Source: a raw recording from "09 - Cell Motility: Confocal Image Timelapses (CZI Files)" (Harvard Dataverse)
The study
Live cells with a constitutive red reporter were imaged hourly in hydrogels (3D culture inferred) under three conditions: Control, Stiff and CondMed (inferred: untreated, gel stiffening, conditioned medium). Each had three gels and three fields per gel, in four sessions. Species, cell type, gel composition, treatment timing and dose, and the meaning of hour 0 are not stated.

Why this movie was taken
It is one raw recording of a collection made to track cell motility, not chosen for an event. It shows CondMed, gel 3, field 2. Left (grey): red reporter, maximum projection of 27 planes (nominal step 5.67 µm), so depth is lost. Right: the same signal in red over brightfield from the middle plane only, used by the authors to track gel drift. Confocal, 10x/0.30; each panel is 639 µm wide, 1.07 µm/pixel. Ten frames, 1 h apart, labelled hours 65-74 (file clocks suggest up to 1 h earlier). Contrast is fixed within the movie; the brightest parts saturate. Drift in xy and focus is uncorrected: shared motion is gel or stage drift, and cells may brighten or fade by changing depth. Objects without red may lie outside the imaged depth.

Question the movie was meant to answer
Do the labelled cells change position or shape over these 9 h, once motion shared by the whole field is discounted?

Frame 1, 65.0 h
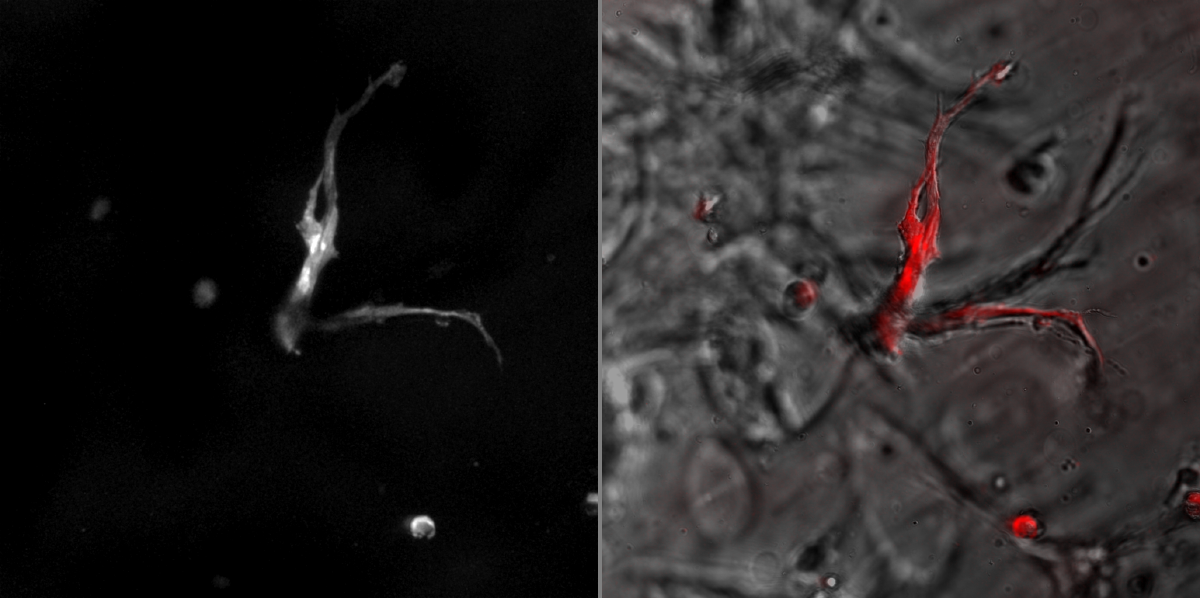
Cells carrying a constitutive reporter are living in a hydrogel, probably embedded in 3D, after exposure to what is inferred to be conditioned medium. The reporter probably fills the cytoplasm and shows where the body and processes lie; its brightness says little about signalling state. In other 3D cultures, mesenchymal-type cells extend pseudopods tipped by actin-driven protrusions such as filopodia, grip the matrix and pull with myosin, and they must squeeze through pores or cut the matrix with proteases [PMC6158345]. Soluble factors in conditioned medium can alter any of these steps. Hourly imaging will test whether these cells move or reshape beyond shared gel drift.

At 65 h the main structure is already fully spread. A thick, bright body continues into a tapering arm that splits and rejoins around a gap, with its tip roughly 330 µm from the base of the body. Small spikes project from the arm: a faint stub at the bend, a longer one of about 17 µm just behind the tip, and a small hook at the base. A thinner, dimmer process leaves near the base and reaches fine strands in brightfield. Such reach suggests established adhesion, and possibly two or more touching cells, which the projection cannot separate. Several compact, rounded labelled cells lack visible processes; they may be unspread, detached or dying. Unlabelled strands in brightfield run beside the spread cells and could be non-expressing cells or matrix features. One frame cannot show whether anything is migrating.

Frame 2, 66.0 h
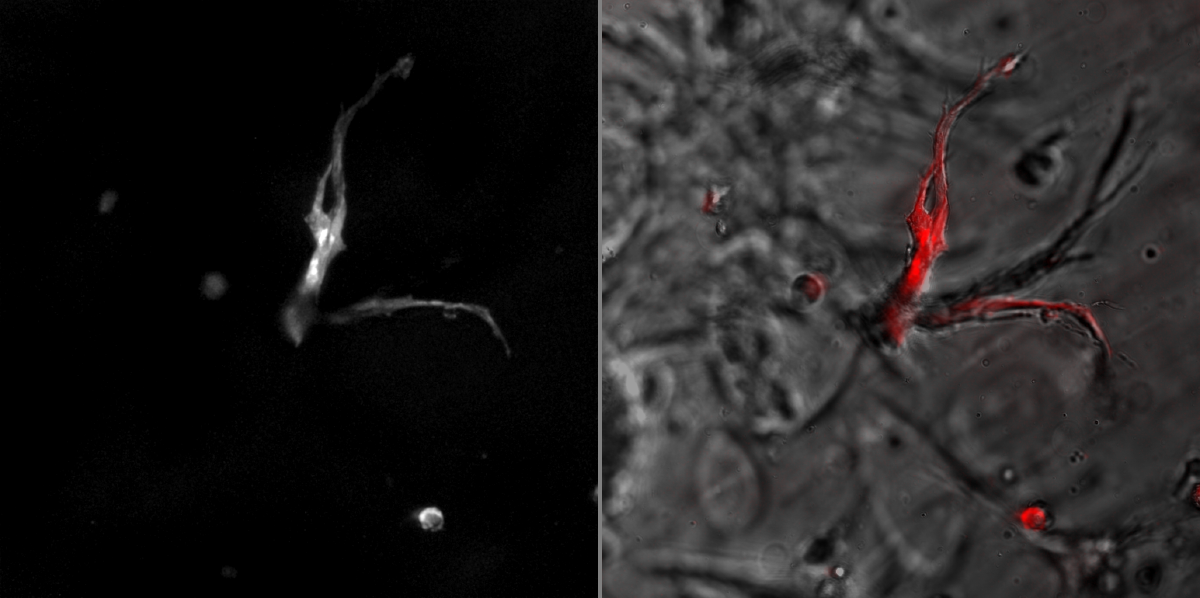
The spread cells hold their position and overall shape over this hour. The whole field shifts together by about 12 µm: the long arm's tip, its base, the thinner process, the compact rounded cells and unlabelled brightfield features all move in nearly the same direction and by nearly the same distance. Gel or stage drift therefore explains most of the displacement, and no cell clearly migrates relative to its neighbours.

The forked arm keeps its gap and its side spikes, including the one behind the tip, and neither main process clearly lengthens or retracts. This suggests that adhesion and contractile tension are roughly balanced, probably with the cytoskeleton turning over inside a stable outline. The small labelled hook at the lower end of the base is no longer seen, although the base around it is as bright as before. The cell may have withdrawn or folded in a short protrusion of only a few micrometres, which would be edge activity rather than retraction of the process. The rounded cells extend no visible processes. Their stillness fits cells that are unspread, confined or dying, and does not distinguish among these.

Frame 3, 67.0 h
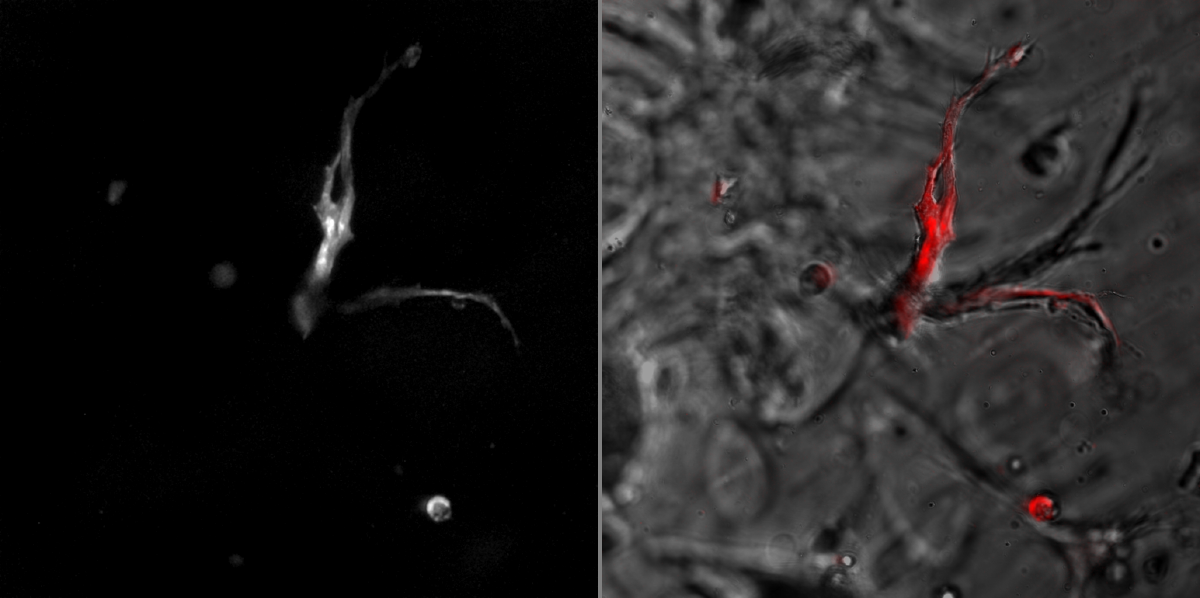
The spread cells remain anchored for another hour, and none clearly migrates. The long arm's tip, the thinner process and the compact labelled cells all shift the same way by about 13-15 µm, so most of the motion again belongs to the gel or stage. The arm keeps its fork and gap, the thinner process keeps its bend, and the base's lower end travels with the field to within 1-3 µm, which fits durable adhesions holding an outline under tension.

The arm's fine spikes do change. The one behind the tip reaches about 23 µm, up from about 15 µm, while the stub at the bend almost disappears. Opposite changes on one arm are hard to explain by brightness alone, so short protrusions, probably filopodium-like and actin-driven, may be extending and shortening independently. Changing tilt remains possible.

Fine striations around the base are clearer in brightfield and could be matrix aligned by traction or thin unlabelled protrusions. Small particles sharpen at the same time, so a focus shift also explains them. The thinner process dims near its start without losing reach. The unlabelled mottling left of the base is rearranged more than most of the field, though the focus shift may contribute. The rounded cells show no protrusions.

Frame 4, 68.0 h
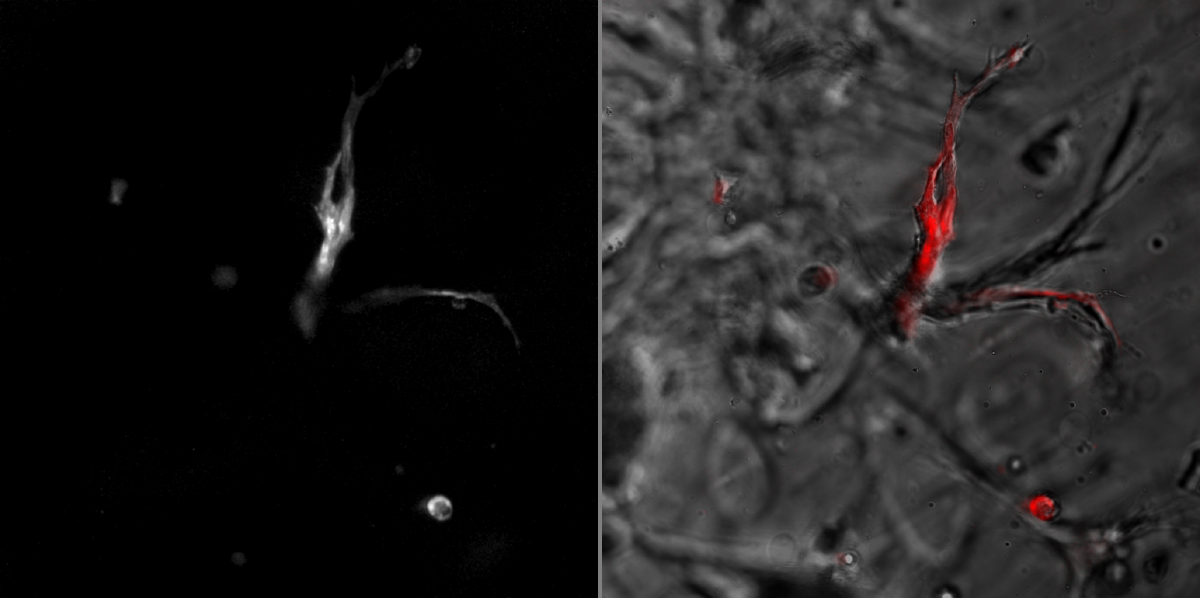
The spread cells stay anchored, but the long arm is probably probing its surroundings. A thin side spike, about 25 µm long, now stands where the arm bends toward its tip; only a stub of a few micrometres was visible there an hour ago. Over the same hour the spike behind the tip shortens from about 23 to 12 µm. Shared drift is under 1 µm, and a general gain or loss of brightness would not lengthen one spike while shortening its neighbour. The bend spike is therefore probably a filopodium-like, actin-driven protrusion testing the matrix, although swinging into view from another angle is possible. Neither change shifts the arm's fork, gap or tip.

The base's lower end stays in place while its reporter signal dims. The thinner process keeps its bend and reach. The unlabelled mottling left of the base changes strongly while the rest of the field barely does: a dark patch and a short pale wedge form there. Unlabelled cells moving or pulling on matrix could do this, but local changes in optics above or below the plane remain possible. The far-left rounded cell becomes more upright and angular without leaving its place, and the others extend no visible processes.

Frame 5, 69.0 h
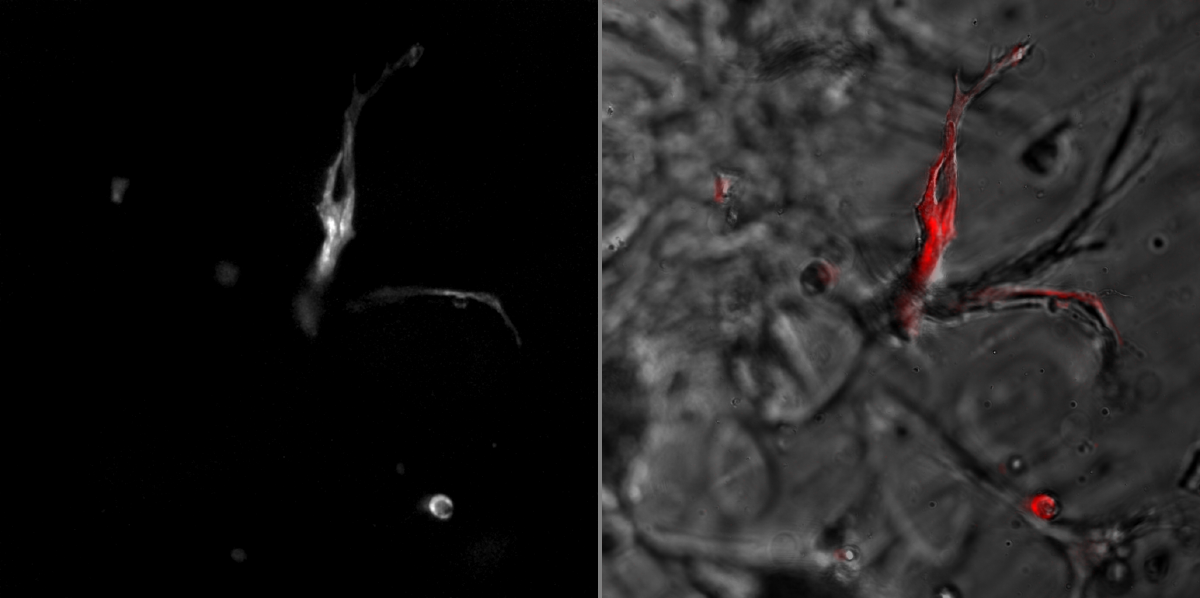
The spread cells hold their anchorage and shape for another hour. The long arm's tip, the base, the thinner process and the rounded cells all shift together by only about 1-2 µm, so none clearly migrates. The side spike at the arm's bend is still there at about the same length, near 25 µm, and the one behind the tip stays short. The bend spike's persistence favours a real protrusion that has become at least briefly stable over a momentary focus effect.

The larger change is in the unlabelled material left of the base. Mottled patches there give way to a long, straight pale band, more than the shared drift can explain. Unlabelled cells moving or pulling on matrix could do this, but this layer is out of focus, and a small depth change could also produce it. The fine branches at the thin process's end have blurred in brightfield while its labelled tip keeps its reach, so this is not evidence of retraction. The rounded cells still extend no visible processes.

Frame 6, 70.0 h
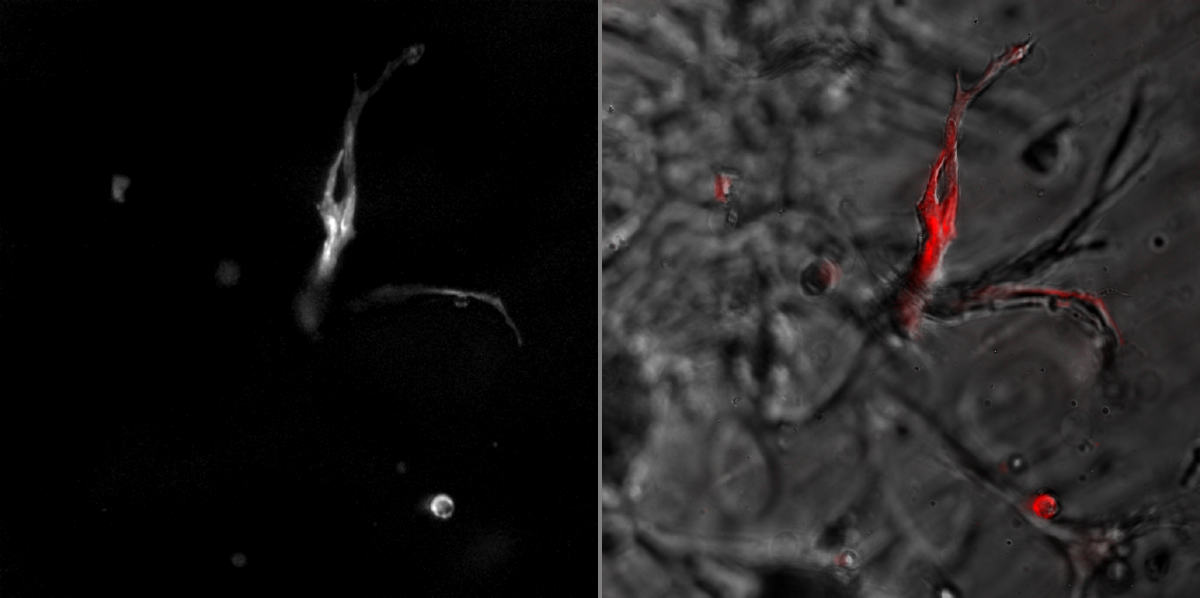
The labelled cells stay anchored and keep their shape for another hour. Shared drift is only about 1-3 µm, and the long arm's tip, its fork and gap, the spike at its bend and the thinner process all keep their arrangement. The rounded cells neither move relative to these nor send out clear processes.

The unlabelled layer left of the base is less settled: the long pale band seen an hour ago has broken into separate patches, with a dark patch widening beside it, and neighbouring mottling has rearranged. The loss could mean that the band itself has broken up, or that something is now covering or refracting part of it; a single hour cannot tell a short-lived structure from a hidden one. The adjacent rounded cell and small particles keep nearly the same sharpness and position, so a focus shift of the whole field explains the change poorly. Unlabelled cells moving at another depth are a plausible cause, but their outlines are too blurred to track, and local optical changes remain possible. Any such activity leaves the spread labelled cells visibly undisturbed.

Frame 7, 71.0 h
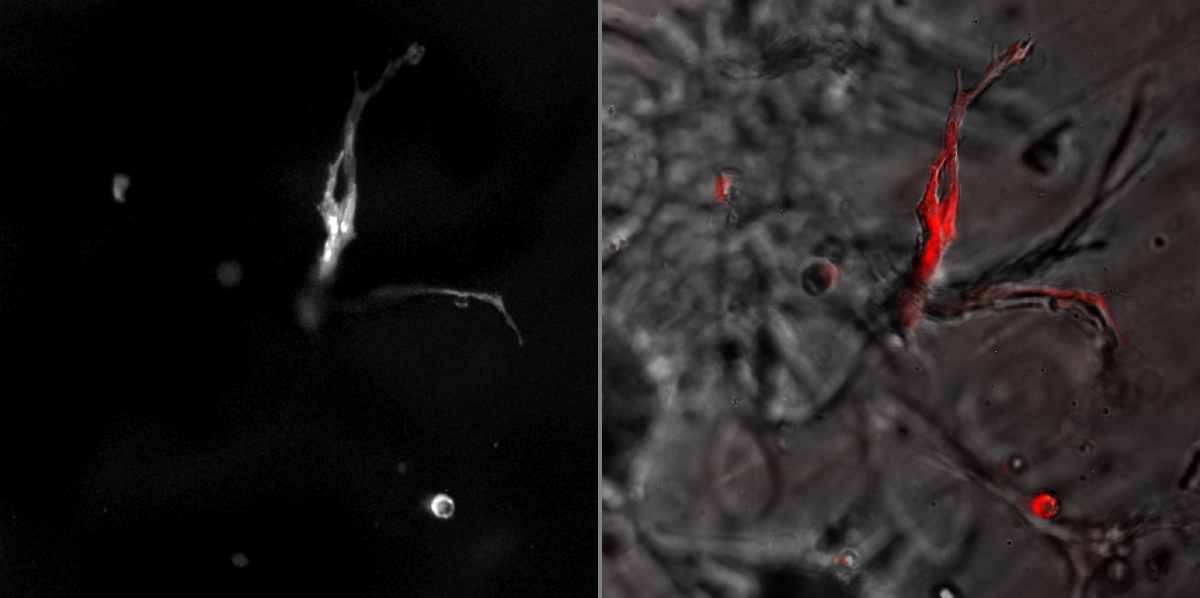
The labelled cells remain anchored for another hour, with almost no shared drift. The long arm keeps its fork, gap, bend spike and tip, and the thinner process keeps its bend and reach, so adhesion and tension still appear balanced. The fluorescent lower end of the base looks slightly dimmer and shorter, but its brightfield outline stays in place, so this is not clear retraction. A faint haze rises across the reporter background, so small brightness changes should not be read as altered expression. The ring-like rounded cell stays put and sends out no visible process.

The unlabelled layer keeps rearranging. The straight pale band left of the base is whole again along the line it occupied two hours ago. A lasting edge or strand that was briefly obscured or bent out of view explains this more simply than a band dissolving and reforming in the same place. At the far left of the field the dark area's edge changes more: one pale patch fades and a narrow pale strip appears below its neighbour, while the dark area spreads and nearby particles barely move. Unlabelled cells shifting or reshaping at another depth would probably fit, but blur prevents tracking them, and changing optics above or below this plane remain possible.

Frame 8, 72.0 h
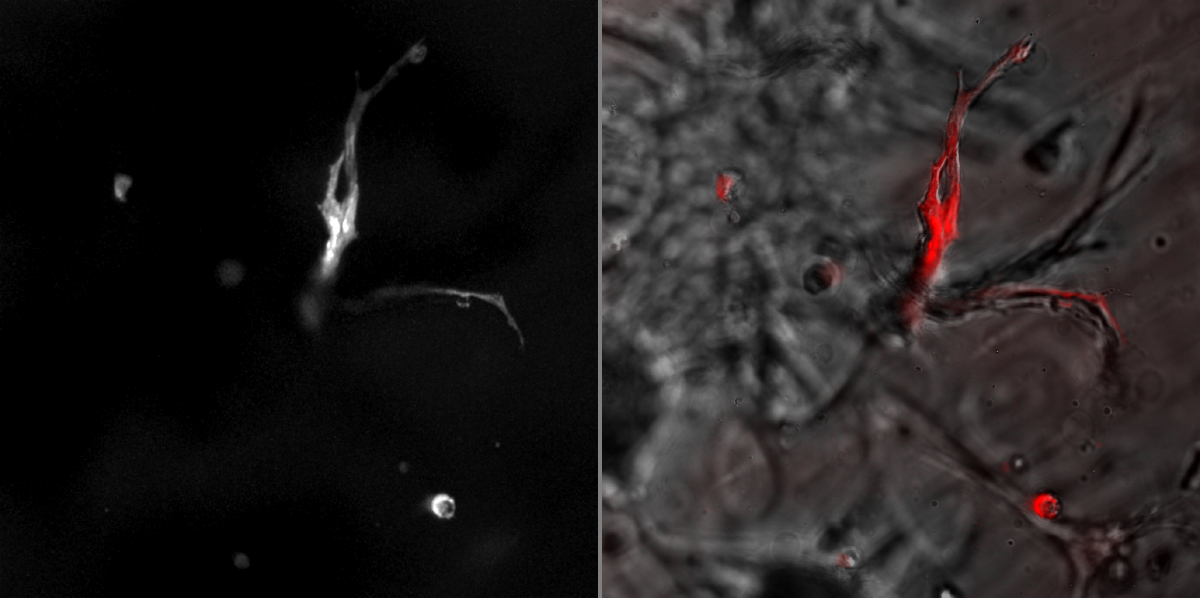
The spread labelled cells stay anchored for another hour, with adhesion and tension apparently still in balance. The long arm keeps its fork, gap and tip, the thinner process keeps its bend and reach, and everything shares a shift of only about 1-2 µm. The spike at the arm's bend still reaches about 28 µm, but its middle has thinned to leave a brighter bead near its end. The base's fluorescent lower end shortens by no more than about 1 µm, so last hour's slight change does not look like the start of a retraction.

The ring-like rounded cell stays in place without visible processes, but its dark centre has become more irregular and its rim less even. Its contents may be rearranging, or the cell may have turned slightly. The rim saturates, so this does not reveal whether the cell is healthy or dying.

The unlabelled mottling left of the base is almost unchanged this hour, and the straight pale bar near the adjacent rounded cell persists. Only the dark area at the far left continues to spread. Whatever was rearranging this layer is therefore intermittent near the base; it may be unlabelled cells, but blur still hides individual cells and optical changes remain possible.

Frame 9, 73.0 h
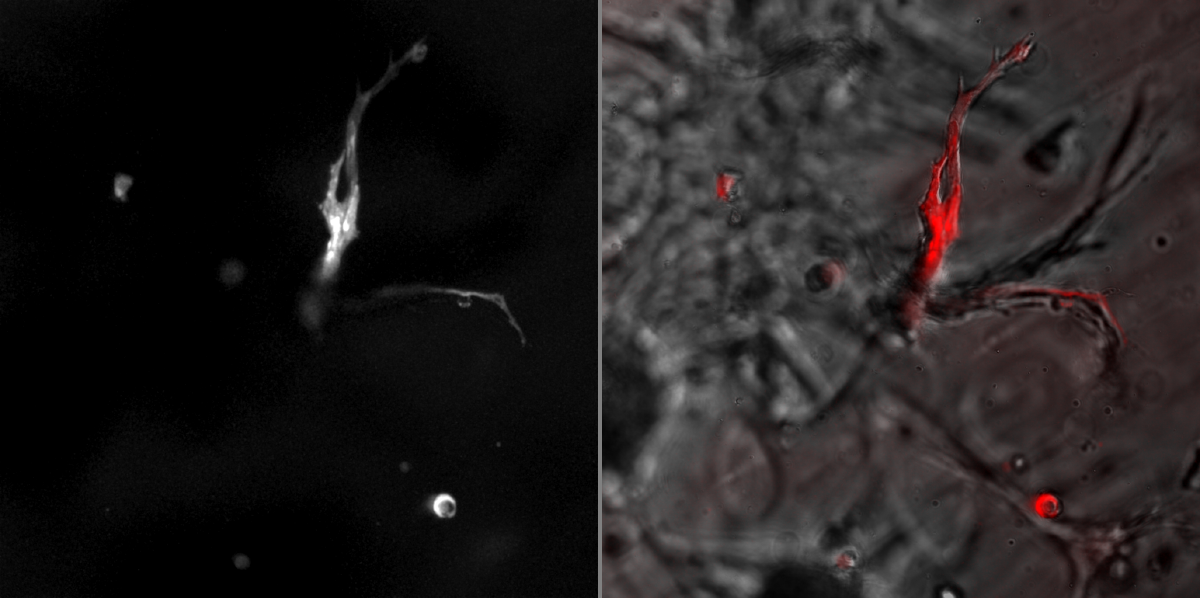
The spread labelled cells stay anchored, with almost no shared drift, so none migrates. The long arm keeps its fork and gap, and the thinner process keeps its bend and reach, but the arm's fine spikes change in opposite ways. The spike at its bend falls to roughly half its length, from about 28 to 13 µm, in both the reporter and brightfield. The one behind the tip, which was short for several hours, again reaches about 20 µm. Such exchange fits filopodium-like protrusions that extend and withdraw from fixed sites while the tip itself does not advance. Changing tilt could alter the apparent lengths.

The ring-like rounded cell has a smoother, more open dark centre again, now lying toward one side with a thicker crescent opposite. Last hour's irregularity therefore did not progress, which fits slight turning or internal rearrangement better than breakdown. The rounded cell far to the left of the arm shows no clear process or displacement.

Left of the base, a darker patch forms beside the neighbouring rounded cell, which stays put, as does the straight pale bar. Most of the surrounding mottling changes little. Such local change may reflect unlabelled cells at another depth, though blur still prevents identifying or tracking them.

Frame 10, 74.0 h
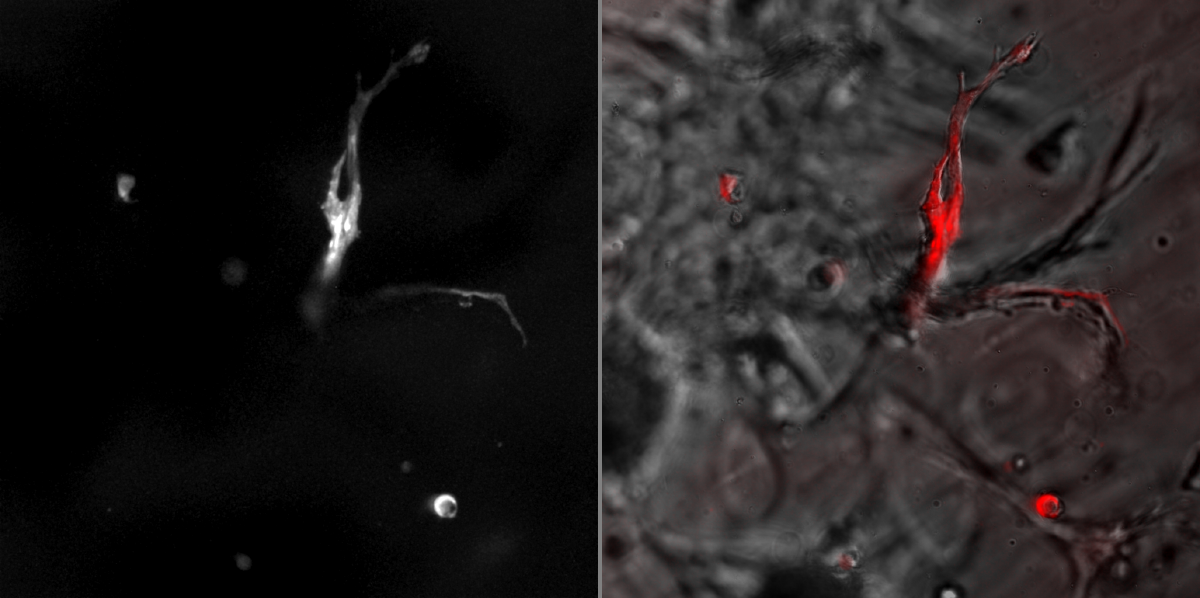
The spread labelled cells finish the recording still anchored. The long arm keeps its fork, gap and tip, and the thinner process keeps its bend and reach, while the field shares a shift of only about 1-3 µm. The spike at the arm's bend is again about 25 µm long, with a bead along it, after standing at half that an hour ago, so its fine protrusions keep changing on a stable arm. The reporter-bright end of the base fades and draws in by a few more micrometres, probably as it leaves the imaged depth, though a slight withdrawal is possible. Across 9 h neither main process clearly extends or retracts, which fits stable adhesions under balanced tension.

The ring-like cell keeps last hour's crescent and stays in place. The far-left cell also stays, but a thin, curved labelled tail now extends roughly 10 µm from its lower end. It may be a new protrusion or a fibre pulled out as the cell edge moved; one frame cannot say whether it lasts, and it shows neither health nor death.

The unlabelled mottling rearranges again, most clearly along the dark area's edge at far left, while the pale bar persists. Motile unlabelled cells remain a plausible but unproven cause. This field alone cannot attribute the labelled cells' stillness to conditioned medium.

